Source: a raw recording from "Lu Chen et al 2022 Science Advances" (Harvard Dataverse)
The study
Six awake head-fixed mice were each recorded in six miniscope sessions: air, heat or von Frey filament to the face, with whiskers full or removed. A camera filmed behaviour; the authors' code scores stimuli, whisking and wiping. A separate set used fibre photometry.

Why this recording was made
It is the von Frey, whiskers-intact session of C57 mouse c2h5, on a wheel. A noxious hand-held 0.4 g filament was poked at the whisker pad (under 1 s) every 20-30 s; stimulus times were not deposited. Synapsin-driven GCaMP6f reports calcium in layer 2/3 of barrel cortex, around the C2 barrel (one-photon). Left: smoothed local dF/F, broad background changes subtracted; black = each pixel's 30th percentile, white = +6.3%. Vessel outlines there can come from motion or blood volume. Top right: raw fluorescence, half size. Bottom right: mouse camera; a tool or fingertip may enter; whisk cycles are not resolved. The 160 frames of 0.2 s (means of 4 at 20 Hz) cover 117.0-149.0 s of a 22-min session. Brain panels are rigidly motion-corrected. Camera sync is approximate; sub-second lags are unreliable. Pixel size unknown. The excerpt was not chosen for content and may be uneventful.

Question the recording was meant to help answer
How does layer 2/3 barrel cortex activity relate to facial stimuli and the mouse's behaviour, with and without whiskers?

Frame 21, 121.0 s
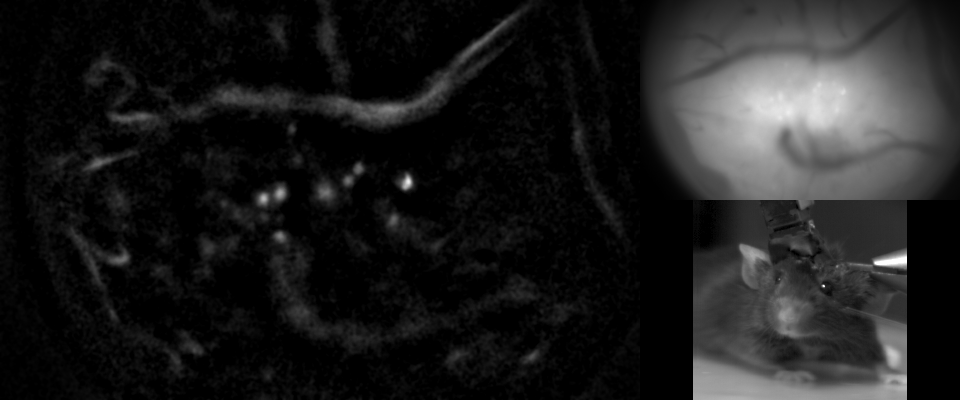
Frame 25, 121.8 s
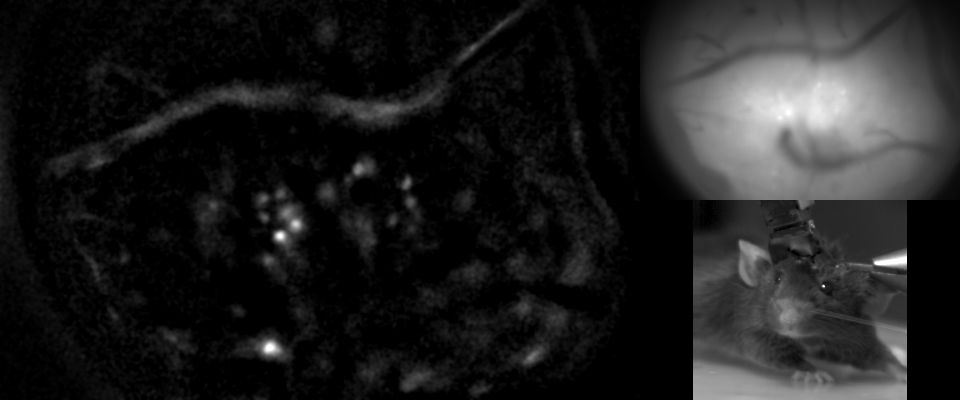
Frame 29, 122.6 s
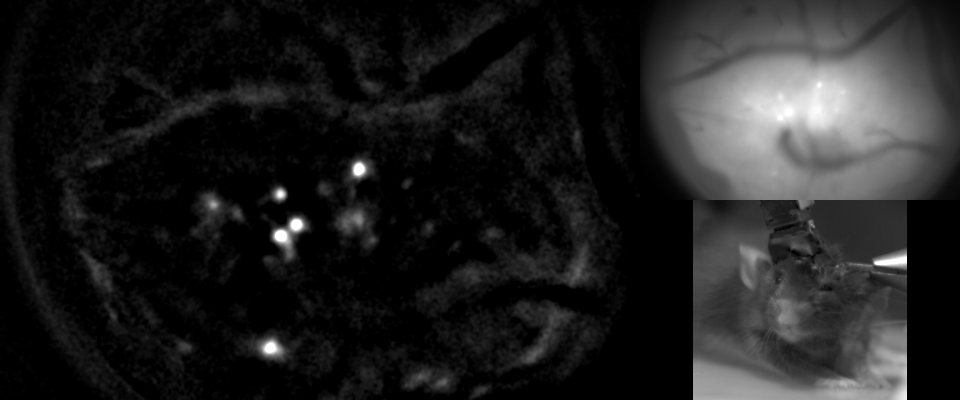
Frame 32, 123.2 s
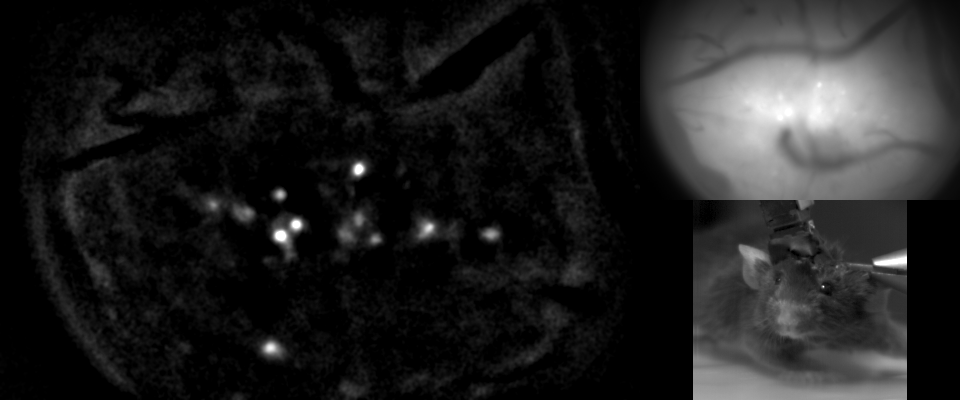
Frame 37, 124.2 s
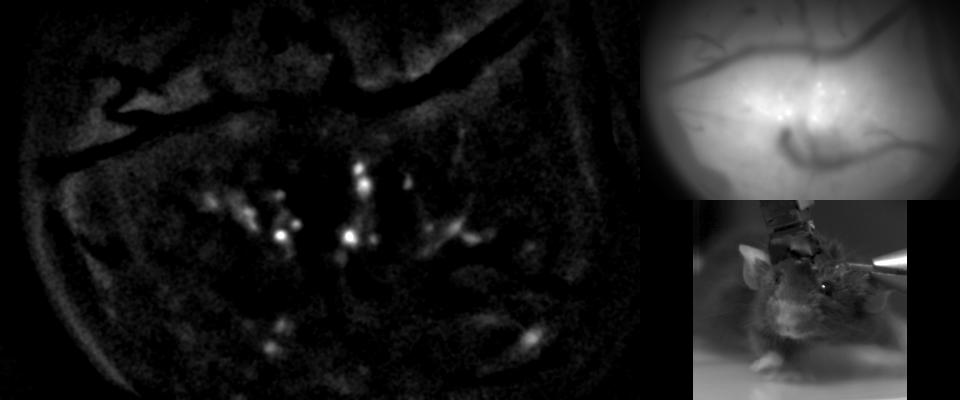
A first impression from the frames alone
Separate poke-weighted and movement-weighted zones hidden by the local dF/F. Seen: the far side climbs as the filament reaches the pad (121.2-121.6 and 141.2-141.8 s), peaks just after bending, and hardly changes at poke-free running onset (138.3-139.1 s). The opposite flank rises with first movement (by 121.0 s), again with poke-free running, and late after each poke. Inference: a contacted-whisker territory may lie beside a zone driven by whisking, locomotion or arousal. Haemodynamics or tilt could contribute.

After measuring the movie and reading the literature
Touch and movement light up different cortex patches
In a half-minute clip from one mouse, one edge of the imaged whisker cortex brightened first at both filament pokes while the opposite side brightened most at the one unprovoked run, and in a clip of the same mouse with its whiskers trimmed the one unprovoked run gave no such brightening.

The first reader saw something real, in one clip. Two parts of this mouse's barrel-cortex window behave differently in raw fluorescence. The lower-right edge jumps as the filament reaches the pad and peaks just after it bends, in 2 of 2 pokes (+22% and +19%). At the single poke-free run onset it gains under 3% and soon loses it, while the left flank gains 11%. The left also peaks late after both pokes. Early poke maps match each other (r=0.86), the two movement maps match each other (0.94), and the two kinds do not match. The local dF/F panel subtracts broad background changes, so it cannot show this.

The split is one of weighting. Later in running, with no filament, the lower right reaches +6.7%. Opposed regression maps add nothing, because the trimmed clip gives them too.

Could the data handling have made it? Sub-pixel motion could add under about 1%, and GFP at running onset changes by about 1%. The 0.2 s averages and the 30th-percentile baseline cannot create opposite timing, though an unknown camera offset would rescale the percentages. One-photon raw signal mixes depths and neuropil, so the zones cannot be assigned to layer 2/3 cell bodies. The excerpt holds only two pokes and one clear run onset. No calcium-free channel exists.

What drives the left zone is untested. Whisking and running could not be separated in the main clip. The same field with whiskers trimmed helps: in its one unprovoked run the left zone does not rise, and its correlation with movement falls from 0.87 to 0.21. A strong poke still lifts it 9.5%, although that coincides with the clip's largest movement. This favours a whisker-dependent drive, by whisking or by brushing the wheel. But trimming also removed the lower-right preference, and poke weight there was larger on the left, so the zones are not fixed poke and movement areas.

In poke 1 the filament passes the cheek as the left first rises, so that rise may be touch. In other whisker-intact mice the split is demonstrated in 0 of 3 and suggestive in 1.

Running and whisking are known to raise activity here (PMC6565743), and whisker somatotopy is textbook. The source paper could not be read. I call it a new case of a known kind. The decisive test is to fit poke, run and whisk maps over the full sessions of all six mice, whiskers full and trimmed.

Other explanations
1. Left zone is limb or trunk S1, or a locomotion/arousal signal independent of whiskers (about 20%). For: r=0.87 with body movement; a left-face motion proxy does no better (0.87). Against: no rise in the one unprovoked trimmed run, with run intensity not calibrated between clips.

2. Lower-right patch is a nociceptive or dysgranular region, not a touch column (about 10%). For: PMC9243138 separates noxious and tactile territories, with von Frey responses peaking at bending. Against: the rise starts before the bend (121.4 s against 122.4 s), and noxious pokes in the trimmed clip do not favour this patch.

3. Haemodynamics, tilt or motion (about 8%). For: no isosbestic channel; a plane fits some maps well (R2 0.93 at the poke 2 peak, 0.89 at poke 1, 0.69 for running), so a tilt-like gradient is not excluded by shape. Against: 10% steps in 0.2-0.4 s and sub-pixel shifts; GFP at locomotion onset changes by about 1% (PMC12119086). The slow 4% fall in vessel-to-tissue ratio is ambiguous near the left zone, where brighter tissue alone would lower it.

4. Passing contact of different whiskers explains everything (about 7%). For: in poke 1 activity jumps from left to lower right as the filament moves from below the eye towards the nose. Against: the left zone rises at 138.3 s with no tool visible.

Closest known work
Nearest: PMC6565743 (opened, passages). L2/3 and L5 of barrel cortex become more active with running plus whisking without touch, more than with whisking alone; lower whiskers were trimmed to avoid treadmill contact. Same: running raises L2/3 activity. Differs: two-photon single cells; no opposed poke and movement territories in the passages read. It also shows running responses without touch, which does not sit easily with a contact-only account here.

PMC9243138 (opened, passages): noxious and tactile input segregate between dysgranular zone and barrel field. Same: facial von Frey, spatial segregation. Differs: 10 g filament, electrophysiology, touch versus pain.

PMC10860602 (opened, passages): inputs behind whisking-related activity in the C2 column. Same: movement signals in barrel cortex. Differs: no map in the passages read.

PMC12119086 (opened, passages): GFP changes of about 1% at locomotion onset. Artefact yardstick.

PMC9250522 (opened, search terms gave no match; abstract only): whisking and passive whisker responses.

Left as new: opposite poke and movement weighting of two patches within one window, in one clip, with a same-field trimmed comparison. Whisker somatotopy itself is established knowledge.

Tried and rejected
Motion or defocus as source: shifts too small. Blood volume: too slow, not fully excluded. Opposed regression maps as evidence: withdrawn, since the trimmed clip gives a stronger anticorrelation (-0.90). A dead left zone in the trimmed clip: rejected, it rises 9.5%. Separating whisking from running: failed; left-face and body proxies both give r=0.87, and the decay after running stops (5.9% to 2.9%, frames 65-71, near zero at frames 76-77) is confounded by indicator decay. Other trimmed movement windows are mixed with pokes: frames 114-120 gave left +1.8%, lower right +1.0%; frames 128-136 gave +0.7% and +0.8%. Other mice: unresolved.

